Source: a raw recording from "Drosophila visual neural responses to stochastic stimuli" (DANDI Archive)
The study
The authors alter ion channel expression in single cell types of the fruit fly motion-detection circuit and ask how the timing of excitatory and inhibitory inputs sets the speed tuning of the direction-selective cells T4 (light edges) and T5 (dark edges).

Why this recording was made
It is one of many, in manipulated flies and genetic controls; nobody chose it for what it shows. This living female carries RNAi against the potassium channel slowpoke in Mi1, an excitatory input to T4. T4 and T5 in the optic lobe express GCaMP6f (brighter when calcium rises); two-photon, 930 nm. Left: fluorescence, fixed contrast. Right: dF/F against each pixel's 25th percentile in this clip, -31.4% (black) to +643.5% (white), dim pixels damped. Clip 0 to 59.69 s, 195 frames, each averaging 4 raw frames (about 0.31 s at the stated 13 Hz; the series header says 3 Hz, taken to be an error). It covers only raw frames 1-780 of 12762. Smoothed 1 px, enlarged 2x; stored frames appear already motion-corrected, so black margins or jumps may appear. Uniform flicker or horizontal stripes are probably stray stimulus light. Stimulus during the clip not stored; scale not recorded; no structures labelled; view may be rotated or mirrored.

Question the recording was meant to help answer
How do T4 and T5 respond to visual stimuli when slowpoke is reduced in Mi1?

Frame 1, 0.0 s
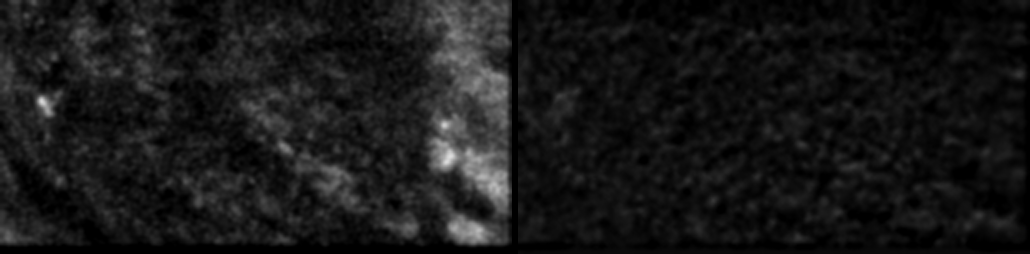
T4 and T5 are the first strongly direction-selective neurons in the fly's motion pathway, and here GCaMP6f reports their calcium. From other work, T4 dendrites in the medulla collect light-edge signals, including fast cholinergic excitation from Mi1, offset in space and time from inhibitory inputs. T5 dendrites in the lobula do the same for dark edges, using Tm cells and CT1. Both send axons to the lobula plate, where four layers each represent one direction of motion.

The slowpoke gene encodes a calcium-activated potassium channel that helps end depolarisation. Knocking it down in Mi1 could alter the time course of excitation reaching T4 and so shift its speed tuning. T5, which lacks major direct Mi1 input, offers a partial internal comparison.

The T4/T5 population starts near its resting calcium level: dF/F is low and grainy throughout, with no terminal or layer clearly active, including in the close-up. Raw fluorescence is uneven, strongest in a clumpy strip along one edge and weaker in an oblique band and one small spot. This probably reflects the density of labelled processes or indicator level rather than current activity. Which neuropil each belongs to cannot be settled from this frame, nor can any effect of the knockdown.

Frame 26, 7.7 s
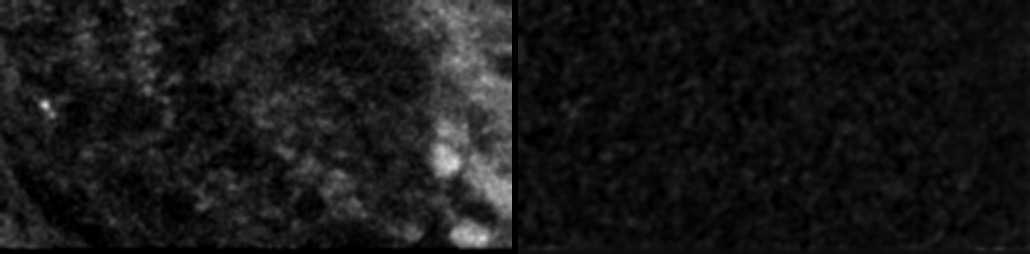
The T4 and T5 cells stay quiet for these eight seconds. No layer, terminal or patch rises and holds in dF/F, and the faint grain at the start only settles slightly by about 1 s, with no local source that would mark a calcium response. The bright clumps along the edge, some now clearly rounded, keep their shape and brightness while their dF/F stays flat. This supports the earlier reading that they reflect dense or strongly labelled structures, perhaps cell bodies or thick processes, rather than active ones.

In other work, T4 and T5 respond weakly without motion in their preferred direction, so this quiet would fit a blank or static screen, though the stimulus is unknown. GCaMP6f would probably reveal strong, sustained firing-like drive at this frame rate, but small transients could be lost in the noise and the wide dF/F scale. Reduced slowpoke in Mi1 is therefore not producing obvious, ongoing T4 activation here; its effect on evoked timing remains untested.

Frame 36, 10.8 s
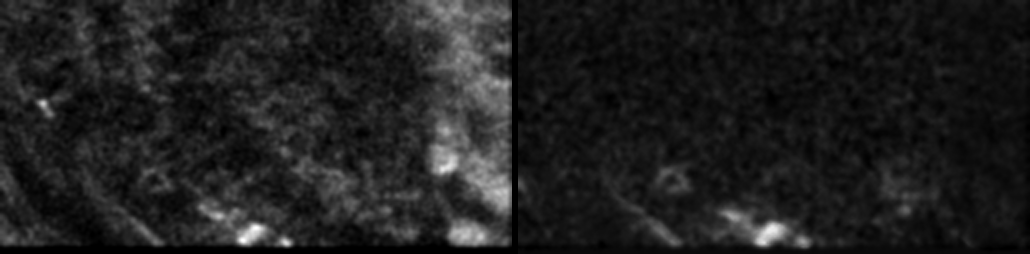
T4 cells are probably beginning to answer a bright edge entering their part of the visual field. From about 8.5 s the whole picture lifts slowly, by a similar amount in empty and in brightly labelled areas. That suits stray screen light, so the screen is probably brightening. A fibre beside the dark gap then grows brighter from 9.8 s, a speck appears at the border where that fibre leaves the field at 10.2 s, and by 10.8 s a cluster of clumps is bright there, with a faint ring nearby.

The rounded clumps keep their pattern and move by less than a raw pixel, which argues against new tissue sliding into focus. Rising calcium in processes that are dim at rest would also make them seem to appear, and their low baseline makes dF/F large. In other work T4 answers moving ON edges and hardly answers OFF edges, while T5 does the reverse (PMC7069908). T4 is therefore the likelier source, though the shared indicator cannot prove it.

The fibre is probably an axon or neurite of the responding cells. Without the edge's speed or a control, slowpoke's effect cannot be read.

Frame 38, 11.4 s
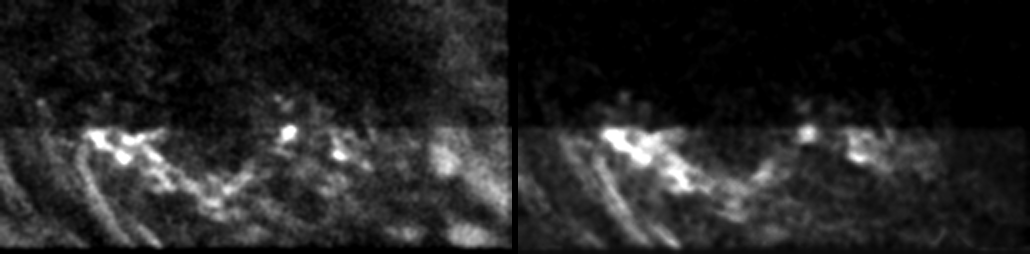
Calcium is probably spreading from one group of T4 processes to the next as the bright edge moves across the eye. At 11.1 s the faint ring has become a bright C-shaped clump on a chain of branches. By 11.4 s a continuous, jagged band lies farther from the border where the first clumps lit, with a bright spot and clump along its rising side. Because the optic lobe is retinotopic (PMC5582866), a moving edge should recruit neighbouring columns in turn, so the band's outline is redrawn without the tissue moving. Many beads do stay in place from one frame to the next while their brightness changes.

Beside the dark gap, parallel fibres brighten too, probably axons or neurites of the active cells. The rounded clumps remain recognisable in their places, which argues against a new depth. The abrupt dimming of the upper half at 11.4 s is blank margin left by frame alignment, not falling calcium.

The chain looks like branched, beaded arbors or terminals rather than cell bodies. With edge speed and a control fly unknown, it does not show what reduced slowpoke in Mi1 does.

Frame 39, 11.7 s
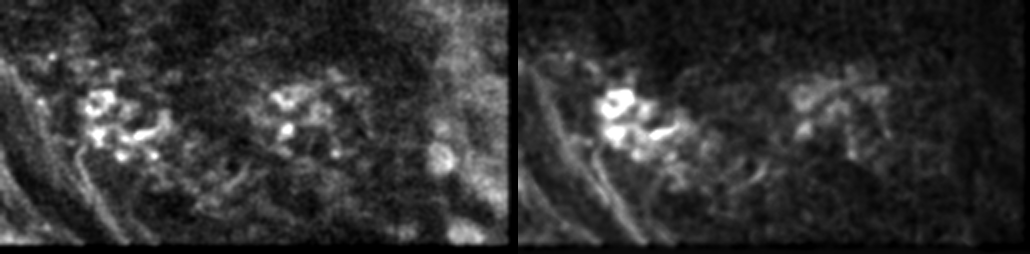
The T4 response has probably moved on to the next columns, leaving two active patches side by side. Within 0.3 s the dipping middle of the band goes dark, while small loops and beads light up farther from the starting border in both patches. GCaMP6f dims this fast in the movie: at single beads in this response the signal typically halves in about 0.4 s. One group fading as the next rises would redraw the outline just as seen.

The two patches advance together, so they may be the same visual position represented in two layers or two neuropils, although neither can be named here. Beside the dark gap the parallel fibres can now be followed further as a long oblique bundle, perhaps axons carrying the signal between neuropils, and the small spot there brightens as well.

The rounded clumps hold their pattern, shifted by only one or two raw pixels, so a modest sideways movement is present but does not explain the patches. Field-wide screen light continues to rise. The strong response shows that these cells can still be driven with Mi1 slowpoke RNAi, but not whether timing is altered.

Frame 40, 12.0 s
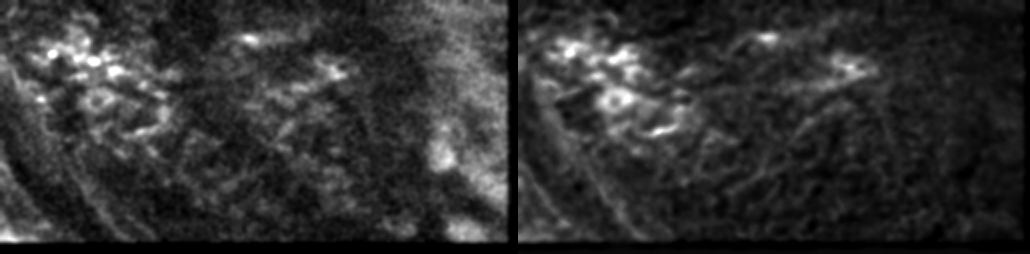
The activity keeps passing along the T4 processes, with one group losing calcium as its neighbours gain it. In the brighter patch the C-shaped loop stays in nearly the same place as a dimmer ring, and the slender process below it also stays put. The clump under the ring almost vanishes, while a cluster of beads lights up above it, farther along the direction the response has been travelling. Structures that hold still while brightness moves between them suit a retinotopic sweep better than a changing depth.

The ring could be a looped neurite or a group of swollen terminals. A cell body is less likely, since fly neurons usually have a large nucleus with a thin rim of cytoplasm and this hole is small, although blur may shrink it.

The second patch advances in step and breaks into separate streaks, and the bundle beside the dark gap fades. The rounded edge clumps keep their pattern within about two raw pixels, so a small shift may blur details but probably does not cause the sequence. Slowpoke's effect cannot be read from one pass.

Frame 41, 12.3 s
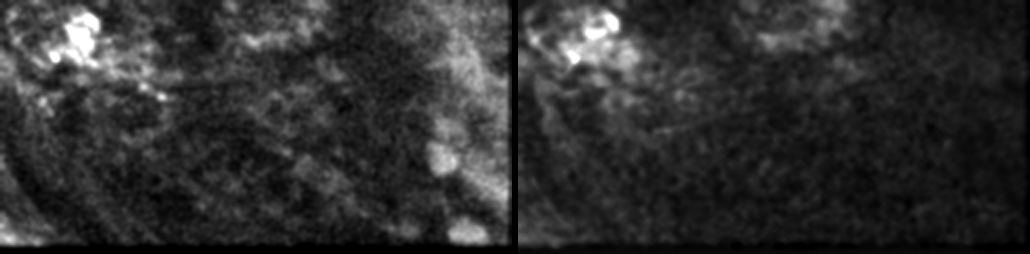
The T4 response has nearly crossed the imaged field and is now concentrated at the border opposite its start. The ring survives as a dim ghost in the same spot, the slender process below it has nearly vanished, and the bundle beside the dark gap has faded further, as expected when calcium falls in columns the edge has already passed. The parts first to light up are now the dimmest.

At the far border, a much brighter, thick-walled group around a small hole replaces the scattered beads, and the second patch becomes a broad, grainy arc at a similar level. The two patches have kept pace throughout, again suggesting matched visual positions in two layers or neuropils. The holed group could be tightly packed terminals or looped neurites, though a cell body cannot be excluded.

The rounded edge clumps look crisp and have barely moved from their resting places, so no swing in depth is needed. Screen light is still raised across the whole field, which fits a bright edge having swept over much of the screen. Its speed is unknown, so the pace of this sweep cannot yet be compared with a fly that has normal slowpoke in Mi1.

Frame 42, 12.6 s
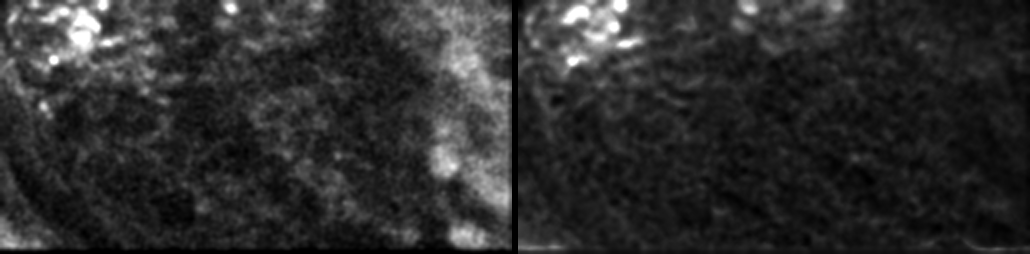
The last T4 columns in view are active while those behind them go quiet. In the brightest group near the far border, several spots keep almost the same spacing, and the fainter signal between and below them fades, leaving separate beads and short streaks, one newly bright beside the group. The thick wall around the hole has thinned and broken into pieces, so looped or beaded neurites, perhaps with swollen terminals, now seem more likely than a single cell body.

The second patch changes from a broad arc into a few compact spots. Elsewhere the fine processes and the ring's ghost sink into the grain, while the rounded edge clumps hold their place.

The sweep took about 1.8 s to cross the field, and each bead was typically above half its peak for about 0.7 s. That brief, passing activity is what narrow receptive fields crossed by a moving edge should give. GCaMP6f decay and the 0.3 s frames lengthen and blur it, so a modest change in Mi1's timing after slowpoke knockdown would be hard to see here.

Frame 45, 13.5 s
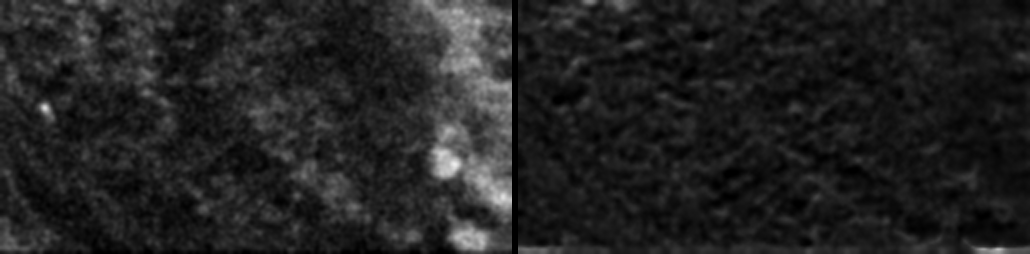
The T4 response is ending as calcium falls in the last active processes and the edge leaves their part of the visual field. The bright group near the far border loses much of its signal by 12.9 s, and by 13.5 s only faint traces remain. Two streaks stay almost in place as they dim, one changing from a bead with a tail into a slim line, perhaps because the swelling and its thinner shaft lose signal at different rates.

Dimming in place, over tenths of a second, is what GCaMP6f decay should look like. The small spot beside the dark gap, which brightened as the sweep passed it, returns to its resting look. Fine streaks in dF/F at 13.5 s coincide with a shift of one to two raw pixels shared by all landmarks, so a small movement lies behind that texture.

The field-wide light, by contrast, stays raised after the neurons fall quiet. This separates the screen's steady level from the cells' brief response. T4 activity ends promptly rather than persisting under Mi1 slowpoke RNAi, but no control is in view to say whether it ends later than normal.

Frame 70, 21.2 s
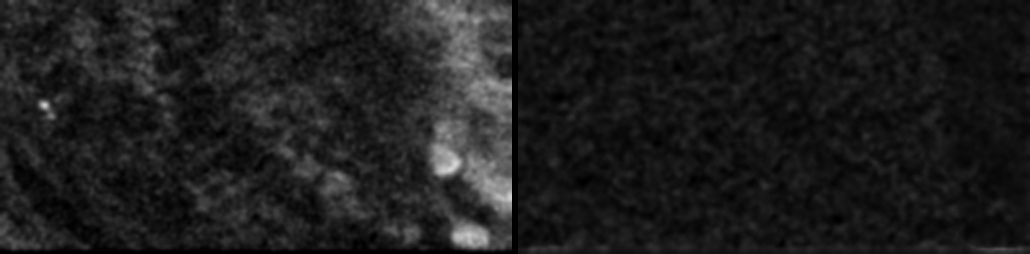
The T4 and T5 population is quiet for almost eight seconds while the screen probably stays bright. The last streaky dF/F texture and traces near the far border have gone by 14.8 s, after which no layer or terminal rises and holds. Yet the whole field stays lighter than in the first seconds, by a similar amount in the dark gap and over the brightest clumps, and begins to fade again only after about 20 s. Calcium confined to T4 and T5 would not do that, so stray screen light is the likely source.

This contrast is informative: the cells responded while the light was changing and fall silent under a steady level, as expected of motion detectors without movement to follow. The rounded clumps, the oblique band and the dark gap keep their places.

The small spot beside the gap now often resolves into two touching beads, probably swellings on one neurite. The brightest rounded clump flickers in texture but keeps its size, so it is probably a cell body or thick process rather than an active terminal.

Mi1 slowpoke knockdown therefore causes no strong ongoing T4 activity under a steady bright screen either.

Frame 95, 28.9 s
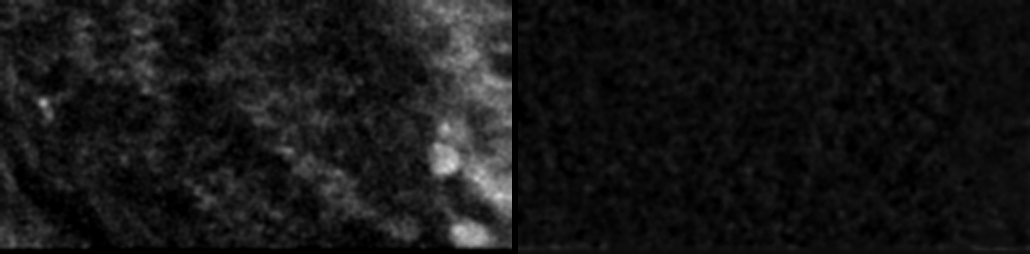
T5 cells are probably answering a dark edge that travels the same way as the earlier bright one. The field-wide light falls from about 20 s and returns to its starting level near 26 s, as it would if the screen darkened. During that fall, at 22.5 s, a short, straight fibre brightens beside the dark gap. By 23.1 s a row of beads is bright near the border where the first response began, by 23.7 s activity lies farther along in two patches, and by 24.3 s only a few spots remain toward the opposite border. Compact spots near the rounded clumps also brighten. All are gone by 25.2 s, and quiet follows to 28.9 s.

In other work T5 responds to moving OFF edges and T4 hardly does (PMC7069908), which makes T5 the likelier source. The response is weaker and smaller than the first, and only partly overlaps it. That could reflect a different share of T4 and T5 processes in this plane as easily as a difference in drive.

Landmarks shift by about one raw pixel, so movement is minor. T5 lacks major Mi1 input, so this response mainly offers an internal comparison; it shows no slowpoke effect by itself.

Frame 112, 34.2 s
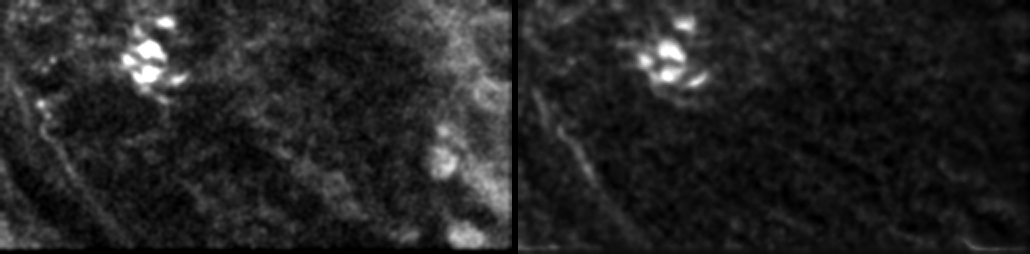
T4 cells are probably responding again, this time to a bright edge arriving from the opposite direction. The population stays at baseline under low screen light until about 32.5 s; then the whole field starts to lift, as it did before the first response. A slender neurite brightens faintly beside the dark gap at 33.2 s, and from 33.5 s beads light up at the border where both earlier sweeps ended. By 34.2 s that neurite runs as one long, continuous line, and about five compact swellings are bright there, some joined by fainter strands. They could be axon terminals or a knotted, beaded arbor.

Starting from the other end suits a reversed edge, because neighbouring columns see neighbouring points in space. Opposite directions should drive different T4 subtypes, whose axons end in different lobula plate layers (PMC5582866), though no layer can be named here.

The two-bead spot brightens too, and thin dF/F edges near the rounded clumps mark a shift of about one raw pixel. The clumps keep their pattern, so a new depth is unlikely. The response is again brief-onset and local; Mi1 slowpoke's effect on its timing needs the edge's speed and a control.

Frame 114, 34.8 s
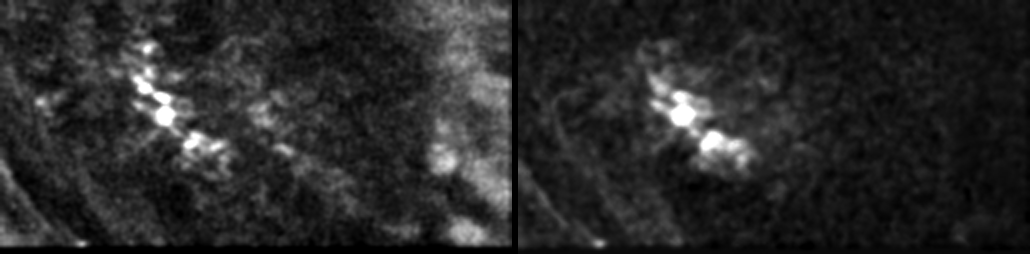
The T4 response is sweeping back across the field, passing from column to column away from the border where it began. Within 0.6 s the border swellings dim as others brighten deeper in, first as a merged mass at 34.5 s, then as a beaded diagonal chain at 34.8 s. Sequential calcium rises in neighbouring retinotopic columns, as a moving edge causes, explain this directly, and some beads stay in place while they fade.

A fainter second group appears beside the chain and keeps level with it, as the two patches did in the first sweep, but the direction of travel is now reversed. The long neurite beside the dark gap gives way to a fainter, broader bundle, and another thin process brightens across the gap; different axons or neurites probably carry signals as different columns become active.

The rounded clumps hold their pattern within about one raw pixel, so tilting of the plane is not needed. The screen light is still rising across the field, which favours a bright edge and hence T4. One pass cannot show whether reduced slowpoke in Mi1 changes how quickly each column rises or falls.

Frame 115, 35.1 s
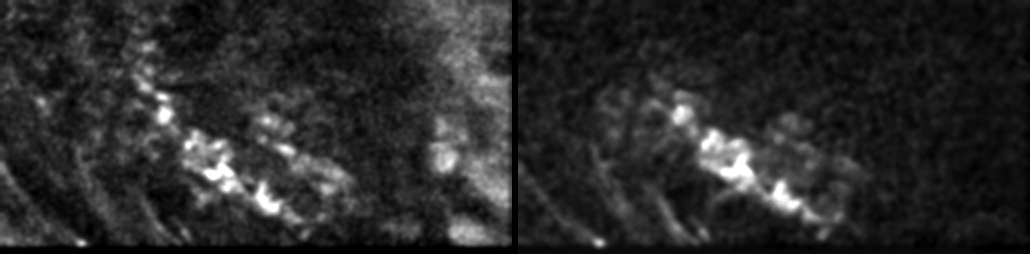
The T4 response continues along an oblique row of swellings, now reaching farther from the border where it started. Within 0.3 s the bead that was brightest dims almost in place, the cluster beyond it opens into several lobes around a small hole, and a new bright pair appears farther along the line. Brightness is being handed on between structures that mostly keep their positions, the pattern expected as an edge crosses adjacent receptive fields.

A thin curved neurite now meets the underside of that cluster, so these are probably terminals or tufts on fine branches rather than a row of cell bodies. A fainter second row running alongside has sharpened, perhaps a neighbouring layer responding at the same visual position. It lies over the oblique band that is faintly visible at rest, so these processes were probably already in the plane before calcium made them bright.

The bundle beside the dark gap resolves into separate curved fibres, perhaps axons active in turn. The rounded clumps hold their place. The response is near its greatest extent, but its strength cannot be credited to, or held against, slowpoke loss without a control.

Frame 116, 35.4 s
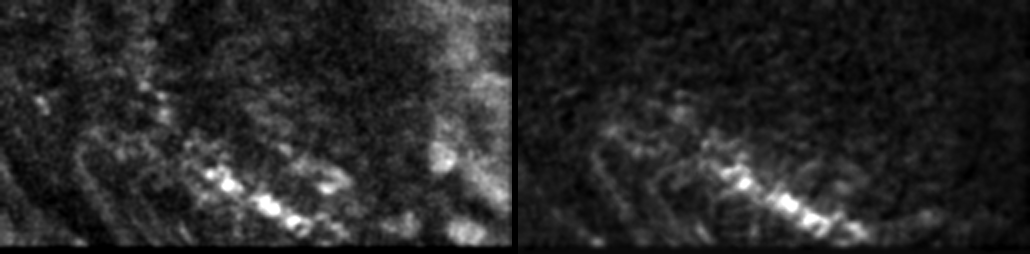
Calcium is falling in the T4 columns passed earliest and rising in those still ahead of the edge's path. Within 0.3 s the many-lobed cluster loses most of its signal and is reduced to one bright bead with a short, bent branch. The next pair of swellings stays nearly in place but becomes more compact, and the beads beyond it brighten, carrying the response toward the rounded clumps. The curved neurite under the cluster remains faintly visible, supporting tufts or terminals on fine branches.

Most beads brighten and dim where they are, so the travelling pattern belongs to the activity rather than to the tissue. The long fibre along the dark gap weakens at the same time, a neighbouring process shows a hooked upper end, and the parallel second row loses its upper part. These can all follow the shift from one set of columns to the next.

A displacement of about one and a half raw pixels is shared by the landmarks, too small to produce the sweep, though it may alter fine outlines. The pace of this handover would be a useful measure of T4 timing, but at 0.3 s per frame it is too coarse to reveal a modest slowpoke effect.

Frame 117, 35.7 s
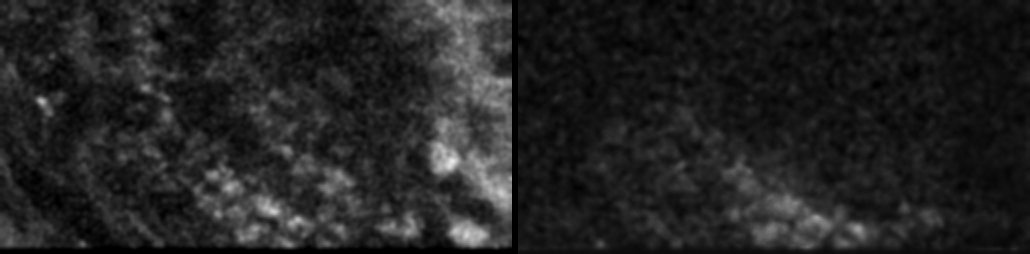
The T4 row loses most of its extra calcium within 0.3 s, as the edge probably passes the last columns in view. The end nearer the rounded clumps stays slightly stronger, as expected since it was recruited last. What remains is a dimmer, broader mosaic of small blobs lying partly over the oblique band visible at rest, and reaching the border where the first sweep started.

Sites in this sweep typically lose half their signal in about 0.3 s, so GCaMP6f decay can explain the collapse. The broad look suits many weakly active processes becoming visible once the brightest beads have faded. The hooked fibre beside the dark gap sinks into the grain, and the two-bead spot, bright earlier in this sweep, has regained its resting form. The rounded clumps hold their place.

The processes used in this direction are largely different from those lit by the first bright edge, which travelled the other way. Segregated direction preferences could produce that, with each direction handled by another T4 subtype and lobula plate layer. So direction-dependent activation seems to survive with slowpoke reduced in Mi1, although a change in its sharpness or timing cannot be judged.

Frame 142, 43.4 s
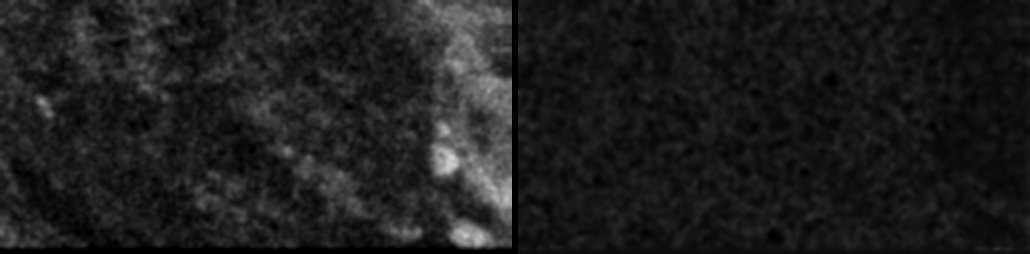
The T4 and T5 population returns to quiet while the screen probably stays bright. By 36.9 s the mosaic of blobs is gone, leaving one short, straight neurite beside the dark gap, near the border where the sweep ended. That too has disappeared by 38.2 s, and no layer, terminal or patch rises in dF/F through 43.4 s. The neurite probably keeps its calcium slightly longer than the beads, or belongs to cells that responded last.

The field-wide light, meanwhile, sits at the same raised level as between 14 and 20 s. The cells are silent although the light is up, so a steady bright screen does not drive them; they respond around the time it changes. This again separates neural signal from stray light.

The rounded clumps, two-bead spot and faint oblique band persist with no local dF/F change, so the resting arrangement is intact. With Mi1 slowpoke reduced, the response ends without prolonged after-activity at this resolution. That argues against a failure to switch T4 off, not against a smaller change in response timing.

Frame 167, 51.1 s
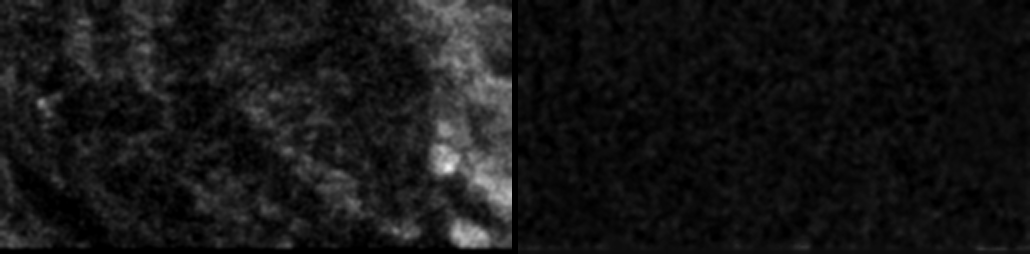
T5 cells are probably responding to a dark edge that travels the same way as the preceding bright one. The field-wide light begins to fall near 44 s and reaches its low level by about 50 s. At 46.5 s a bead brightens near the border where the second bright sweep began, by 46.8 s the next patches along have joined it, and by 47.4 s a chain of beads is lit along the faint oblique band visible at rest. By 48.0 s the strongest signal has reached the end of that chain beside the rounded clumps, and it fades within the next 0.6 s.

A moving edge passing across retinotopic columns explains this order. The falling light makes it an OFF edge, and T5 is the cell known to answer those (PMC7069908). Thin fibres beside the dark gap brighten from 47.4 s, perhaps axons of responding cells; a short segment lingers briefly.

Faint streaky dF/F at 47.4 s comes with a shift of about two raw pixels, but the rounded clumps and two-bead spot remain in place otherwise. As in the earlier dark-edge response, fewer processes light up than with bright edges. T5 lacks major Mi1 input, so it is a partial comparison, not a test, of slowpoke.

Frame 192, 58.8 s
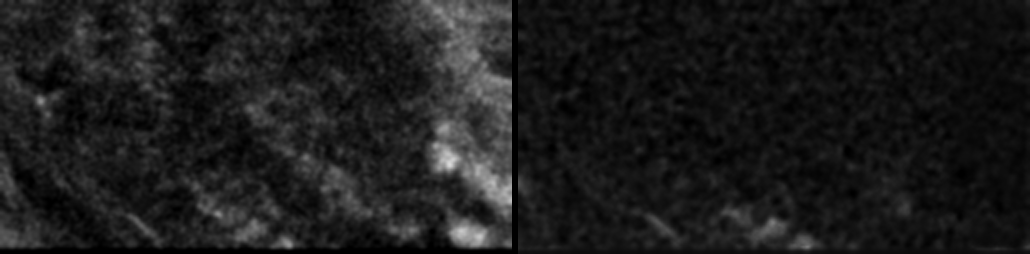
A new T4 response is beginning, probably because another bright edge is entering the visual field. Under the low light from about 50 s no terminal or layer rises, and the cells stay quiet. From about 57 s the whole field starts to lift again. At 58.5 s a short, straight fibre brightens beside the dark gap, and by 58.8 s a few patches, perhaps terminals or tufts, brighten near the border where the first bright-edge response began, over faint texture already there.

The five responses have each come while the field-wide light was changing, three as it rose and two as it fell, roughly 11 to 13 s apart. A repeating stimulus that alternates brightening and darkening explains both rhythms. A fly moving by itself would not change the light equally in the dark gap and over the clumps.

Landmarks shift by only about a raw pixel, so the slightly altered look of the two-bead spot and upper rounded clump is minor. Starting from the first border suggests that the edge's direction has changed back again. Slowpoke's effect in Mi1 cannot be read from this onset, since the edge's timing at these columns is not recorded.

